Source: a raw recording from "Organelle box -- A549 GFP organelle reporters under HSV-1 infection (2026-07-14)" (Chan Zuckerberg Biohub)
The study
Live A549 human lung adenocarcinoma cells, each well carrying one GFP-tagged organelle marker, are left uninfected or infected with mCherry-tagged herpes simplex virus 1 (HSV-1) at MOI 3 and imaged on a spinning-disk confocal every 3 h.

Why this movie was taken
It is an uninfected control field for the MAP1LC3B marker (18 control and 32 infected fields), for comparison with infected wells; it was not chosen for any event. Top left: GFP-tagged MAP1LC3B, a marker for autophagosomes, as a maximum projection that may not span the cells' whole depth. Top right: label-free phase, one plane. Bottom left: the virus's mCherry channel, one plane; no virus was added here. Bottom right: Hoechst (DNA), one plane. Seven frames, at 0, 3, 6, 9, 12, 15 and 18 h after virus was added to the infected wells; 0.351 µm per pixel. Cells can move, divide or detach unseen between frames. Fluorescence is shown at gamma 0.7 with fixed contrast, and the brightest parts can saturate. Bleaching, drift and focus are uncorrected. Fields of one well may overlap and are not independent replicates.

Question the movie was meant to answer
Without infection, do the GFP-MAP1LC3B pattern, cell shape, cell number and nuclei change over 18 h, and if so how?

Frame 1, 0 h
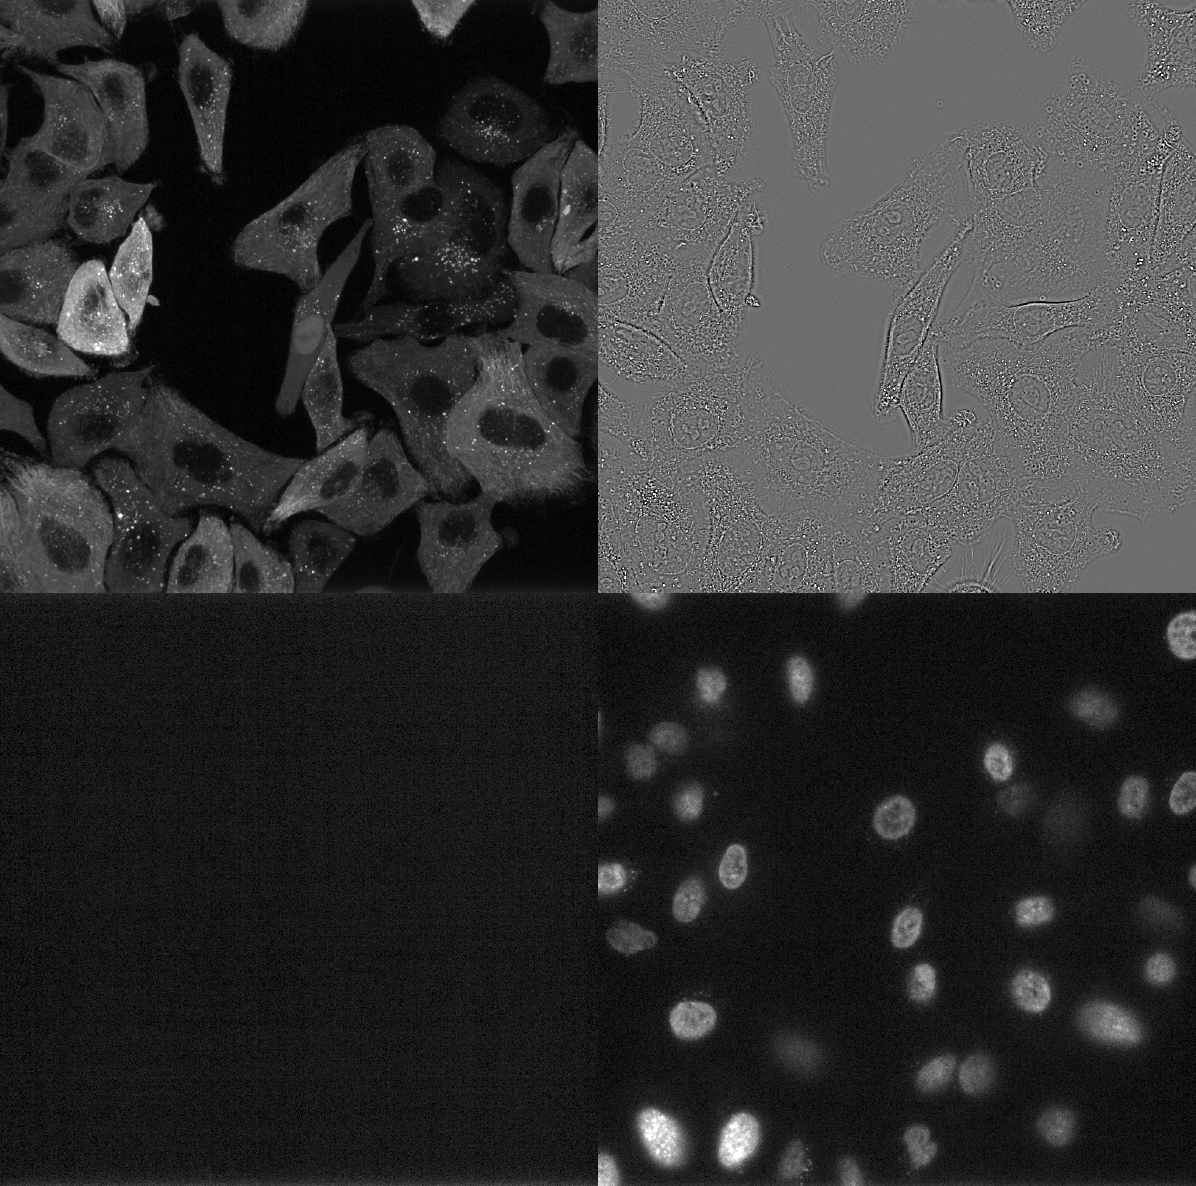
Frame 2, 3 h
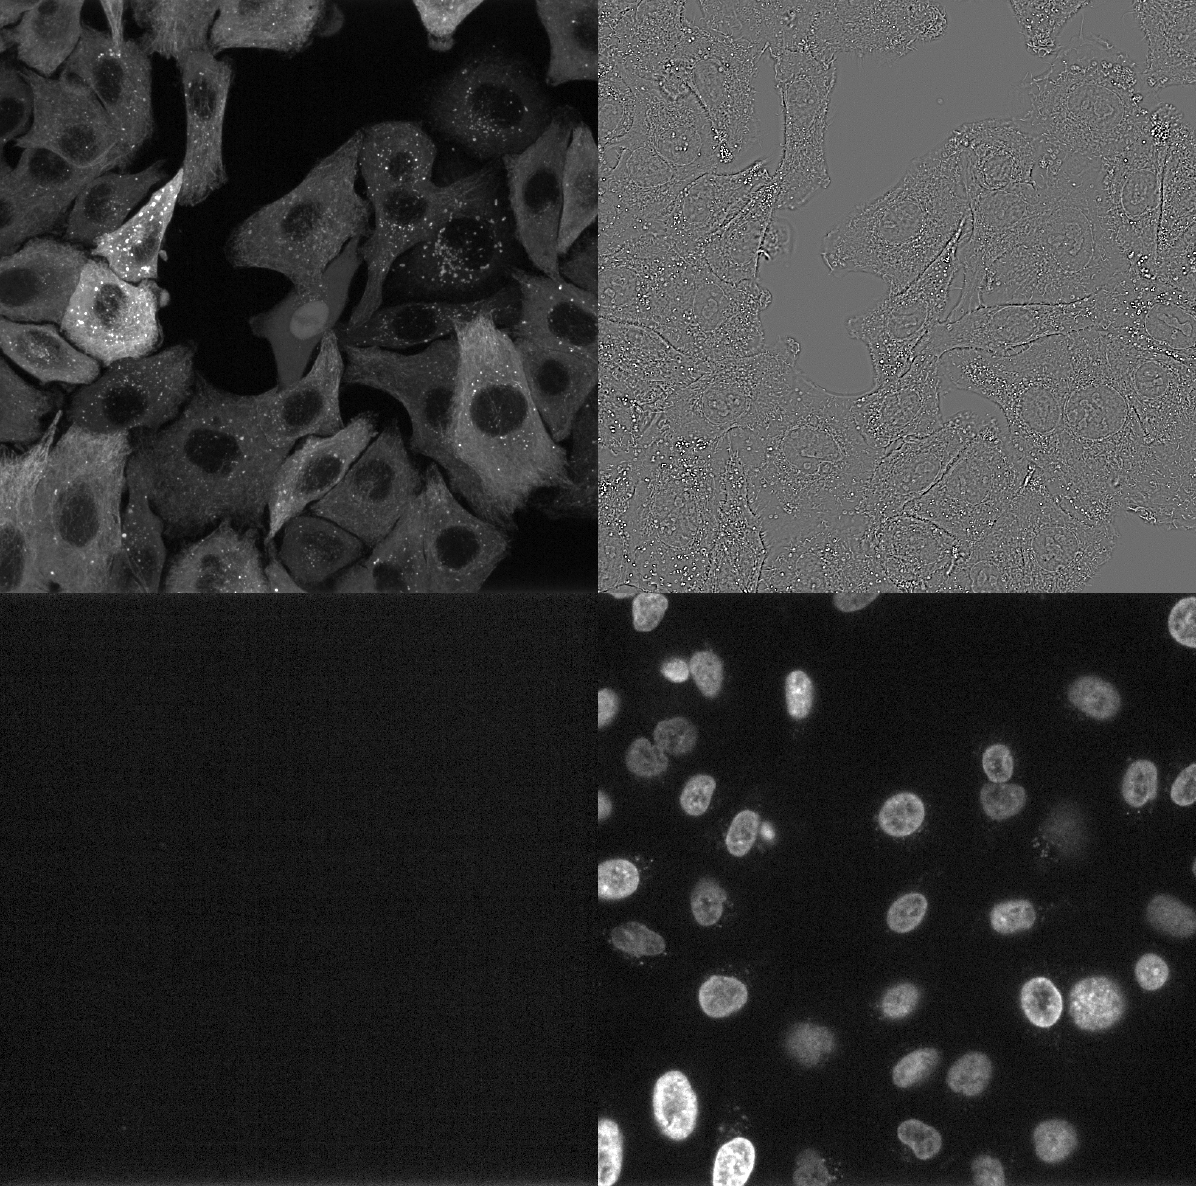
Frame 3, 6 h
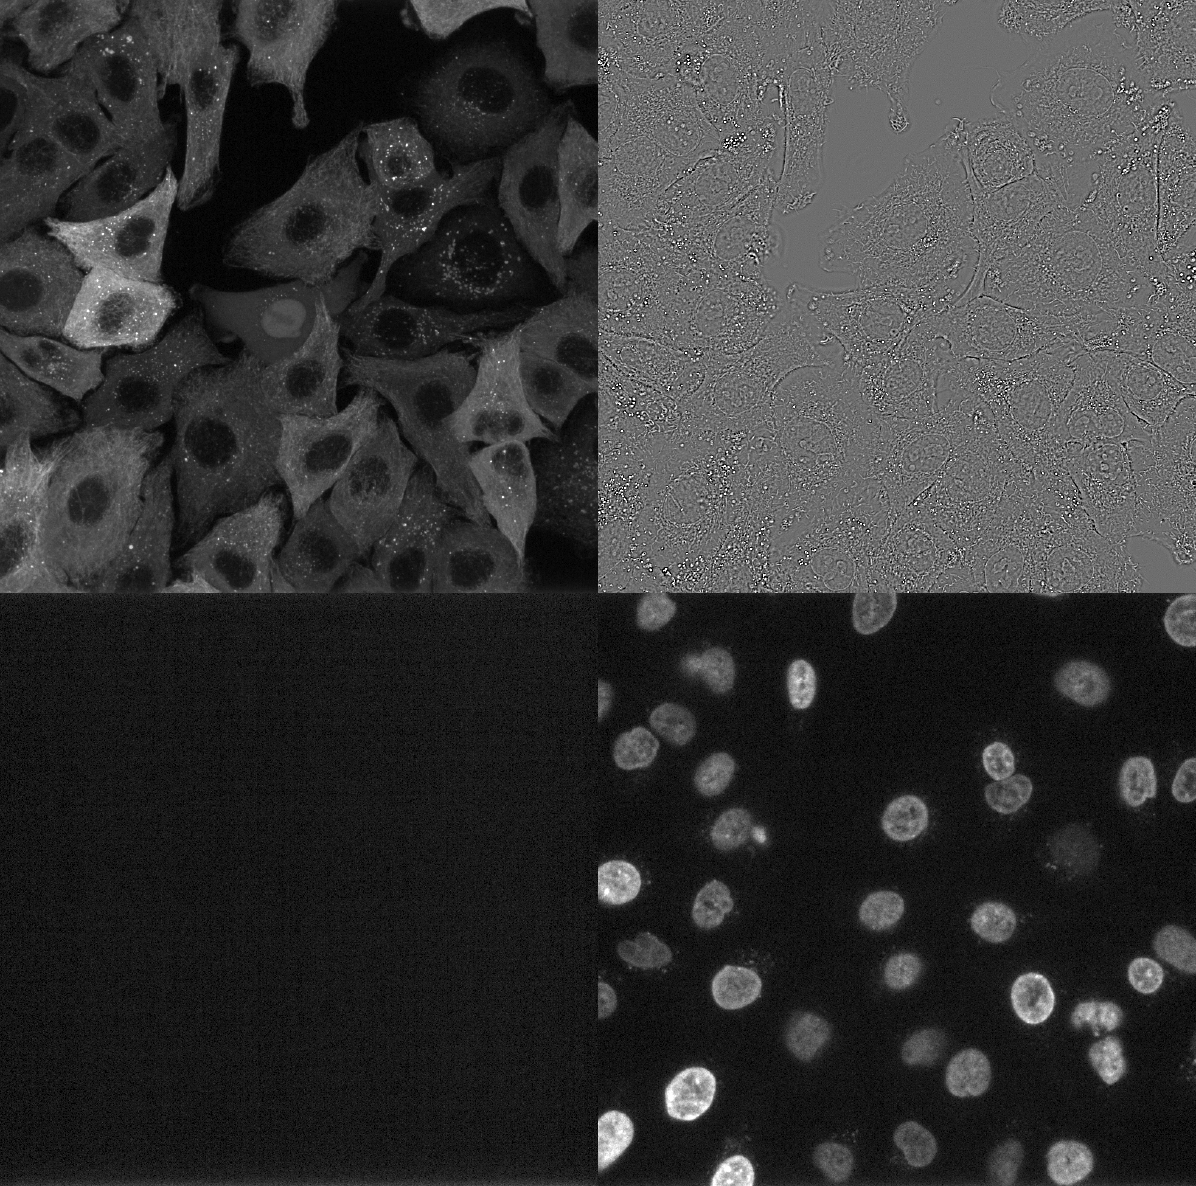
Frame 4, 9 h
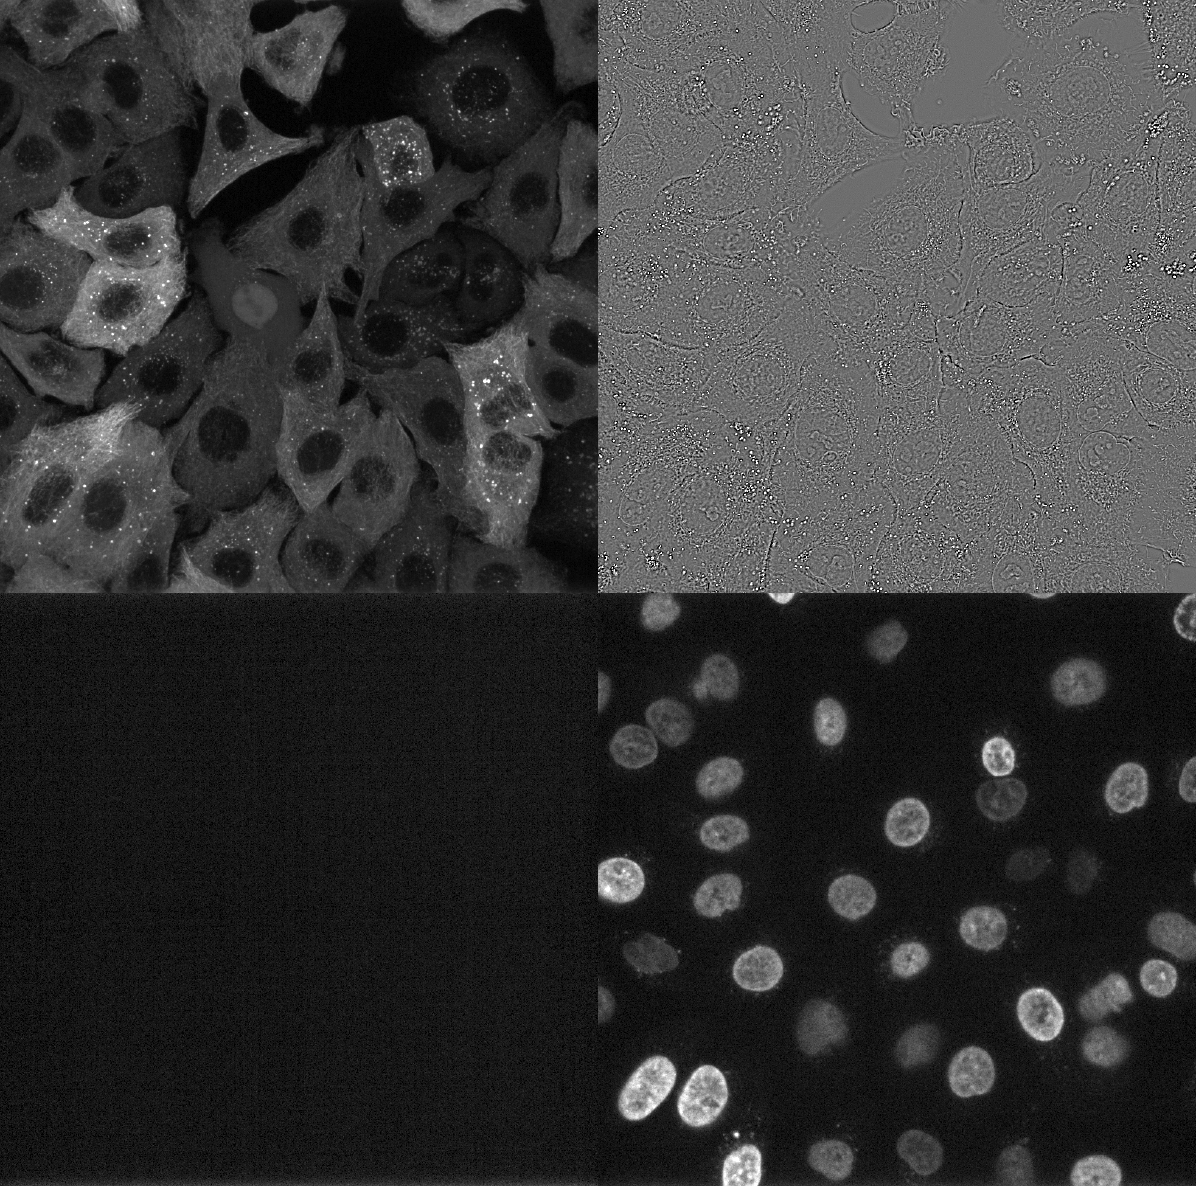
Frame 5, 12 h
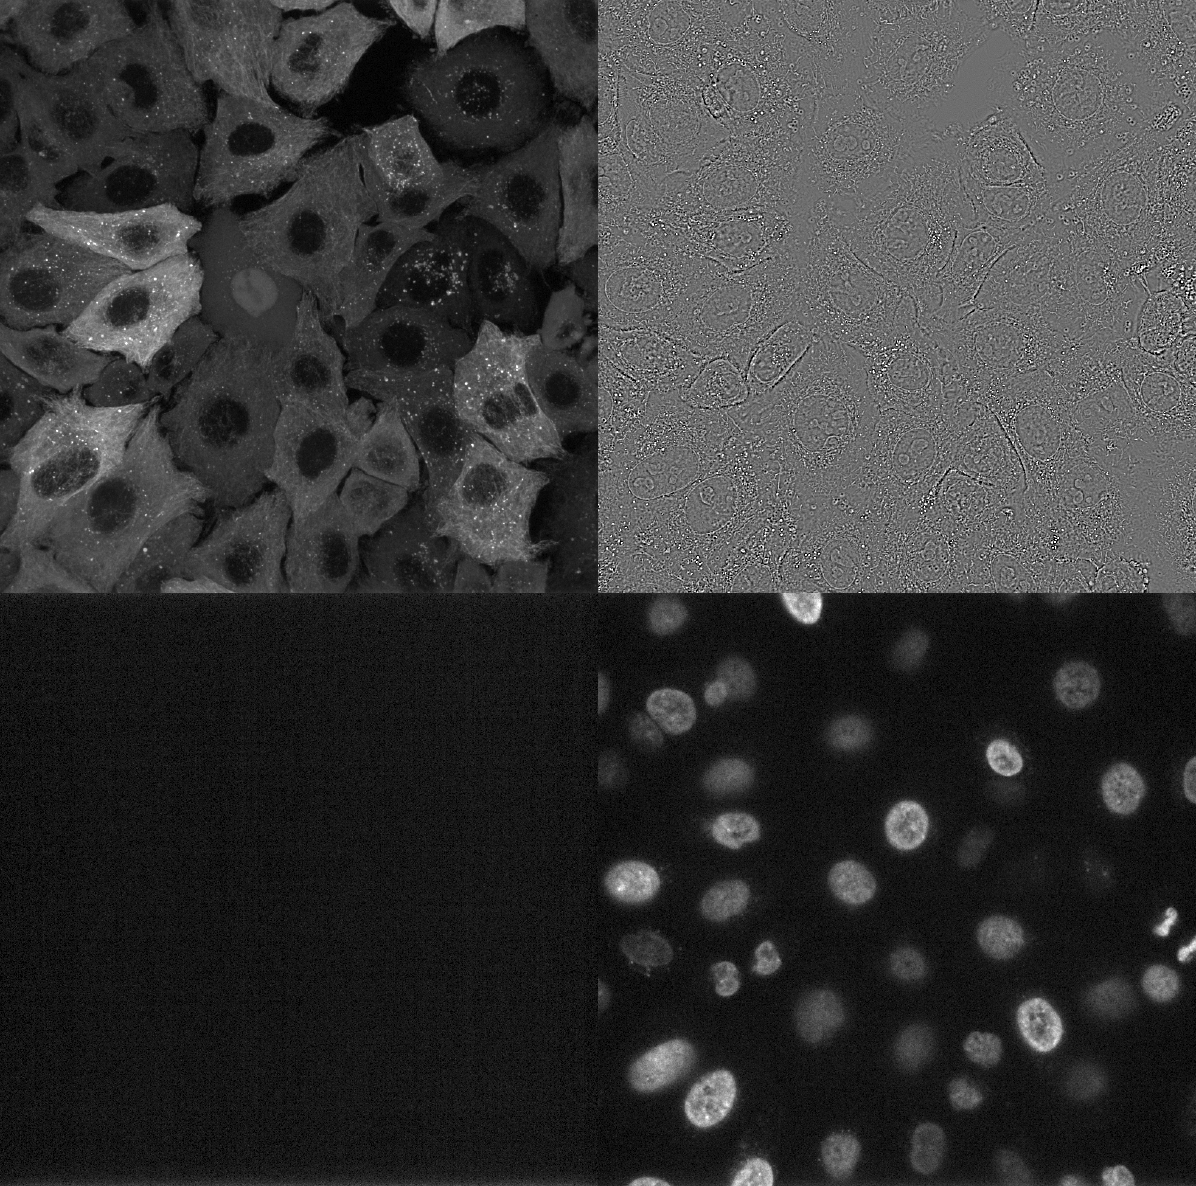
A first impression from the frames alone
Nuclear-enriched LC3 persists through shape change and is rebuilt in both daughters after mitosis. Seen: this cell holds more LC3 in its nucleus than its cytoplasm from 0 to 12 h (about 1.7-1.9 fold in the notes), while most neighbours exclude LC3 from the nucleus. LC3 fills the cell almost evenly at metaphase (15 h), and both daughters are nuclear-enriched again at 18 h (about 1.3-1.5 fold). Known: soluble LC3 shuttles through nuclei, and deacetylation helps nuclear LC3 move out for autophagy. Inference: mitosis mixed the two pools, so a property passed to both daughters must rebuild the gradient within about 3 h. Candidates are a poorly lipidated or altered reporter, an acetylation state, or nuclear binding partners. The few puncta before division fit a reporter that is poorly conjugated. The lower daughter ratio may mean that import was unfinished.

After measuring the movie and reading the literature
One cell family keeps its LC3 in nuclei
In one uninfected lung cancer cell the autophagy marker LC3 was about 1.8 times brighter in the nucleus than around it for 12 hours, spread evenly as the cell divided, and was again brighter in the nuclei of both daughters at the next image, whereas all ten daughters of five other divisions had less marker in the nucleus than outside it.

What could not be tested comes first: the reporter was not sequenced or blotted, endogenous LC3 was not stained, and no optical sections are available. The cause is therefore inference, and the finding rests on one lineage.

In these A549 cells the LC3 reporter is normally dimmer in the nucleus than around it; movie medians are 0.35-0.39 in four uninfected fields. One cell is the reverse, at 1.81, 1.91, 1.90, 1.83 and 1.71 from 0 to 12 h, the highest in 5 of 5 frames. At metaphase the signal over its chromosomes matches the rest of the cell (114 against 100-124). Both daughters are enriched at 18 h, less strongly, at 1.35 and 1.65.

Among 709 filtered interior nucleus-frames, 7 of 7 values above 1.2 are this lineage. Without the filter, which I chose afterwards, 15 of 1087 exceed 1.5; nine are not ours and all nine fail on inspection. In two infected fields, 14 of 147 exceed 1.5, but 13 of 13 crops show a ring outside a rounded cell or a misplaced mask.

In five other divisions, 10 of 10 daughters are below 1 and 8 of 10 at 0.55 or less. Not every pair is clean: one stays at 0.44-0.90 and another young pair rises to 0.73-0.90. Ratios on mitotic chromatin reach 1.42, so I make no claim about where ordinary nuclei start.

The cytoplasm looks smooth. Automatic punctum counts did not show this, because neighbours enter the ring; discs placed by hand inside the cell did, 8 of 11 in the lowest 2%. The maximum projection could inflate the ratio. It is unlikely to create it, since the ratio holds while the cell changes from slender to spread and the GFP edge follows Hoechst.

The nearest paper opened, PMC2843706, reports 1.8-fold nuclear soluble EGFP-LC3, the same for non-lipidatable LC3, even EGFP, and visible re-entry within 300 s. Our value fits soluble LC3, but wild-type reporter gives it too, so a mutant is likely rather than shown. The first reader was right that something in both daughters restores the gradient; the 3 h limit adds little. What remains new is one lineage followed through one division.

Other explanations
1. Normal reporter with altered LC3 partners or acetylation. For: LC3 localisation is partner-dependent (inactive Atg4B shifts it out of the nucleus). Against: nothing measured here specifically favours it. Untested. About 20%.

2. Free or cleaved fluorescent protein. For: smooth, puncta-poor. Against: two other smooth cells read 1.0-1.16, as published free EGFP does; but their identity is unknown, so this is weak. About 15%.

3. Projection or thickness effect. For: GFP is a maximum projection, and a thin cytoplasm reads low, so the size of the ratio may be inflated. Against: same ratio slender and spread, GFP edge follows Hoechst, smooth spread cells elsewhere read about 1.1. About 5% for the enrichment itself.

4. Tracking error. Gaps are 3 h; position, metaphase figure and smooth look agree. Under 5%.

5. Cell-cycle state. Persisted at least 12 h before division; 10 of 10 other daughters are below 1. Under 5%.

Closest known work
Nearest: PMC2843706 (opened). Same: about 1.8-fold nuclear soluble EGFP-LC3, also for G120A; EGFP alone even; slow exchange. Differs: there it is the ordinary state in COS-7 and HeLa; here it is one lineage among excluding A549 cells. A word search for mitosis returned no passage on division; I did not read the whole paper. Left as new: only a single-lineage record of the state before, during and after one division.

PMC4574774 (opened in part): endogenous LC3B, A549 among the lines, is poorly nuclear but nucleolar; broadly like the ordinary cells, except that nucleolar signal was not tested here.

PMC13622259 (opened in part): nuclear LC3 interactome; states that acetylated LC3 is nuclear and exported after SIRT1 deacetylation.

PMC7138195 (opened in part): autophagosome synthesis repressed in mitosis and restored after; warns against LC3 as an autophagy readout there.

PMC4975375 (Kraft 2016): not in the open collection. PMC5129964: abstract only.

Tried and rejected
Rejected: gamma, black level and saturation as causes; virus signal, since the mCherry panel shows only noise at this cell. Withdrawn from my first draft: that ordinary nuclei start at 0.6-0.95 and all fall to 0.24-0.55 (mitotic values run to 1.42 and some pairs stay intermediate or rise), that each lineage returns to its own set point, and that infected movies were negative by eye alone (raw ratios above 1.5 occur there and were traced to the ring or mask in 13 of 13 crops; one of the 14 was not cropped). Late nuclear fill in one infected C4_10 cell that keeps puncta was seen by eye only. Automatic punctum density failed as a test.

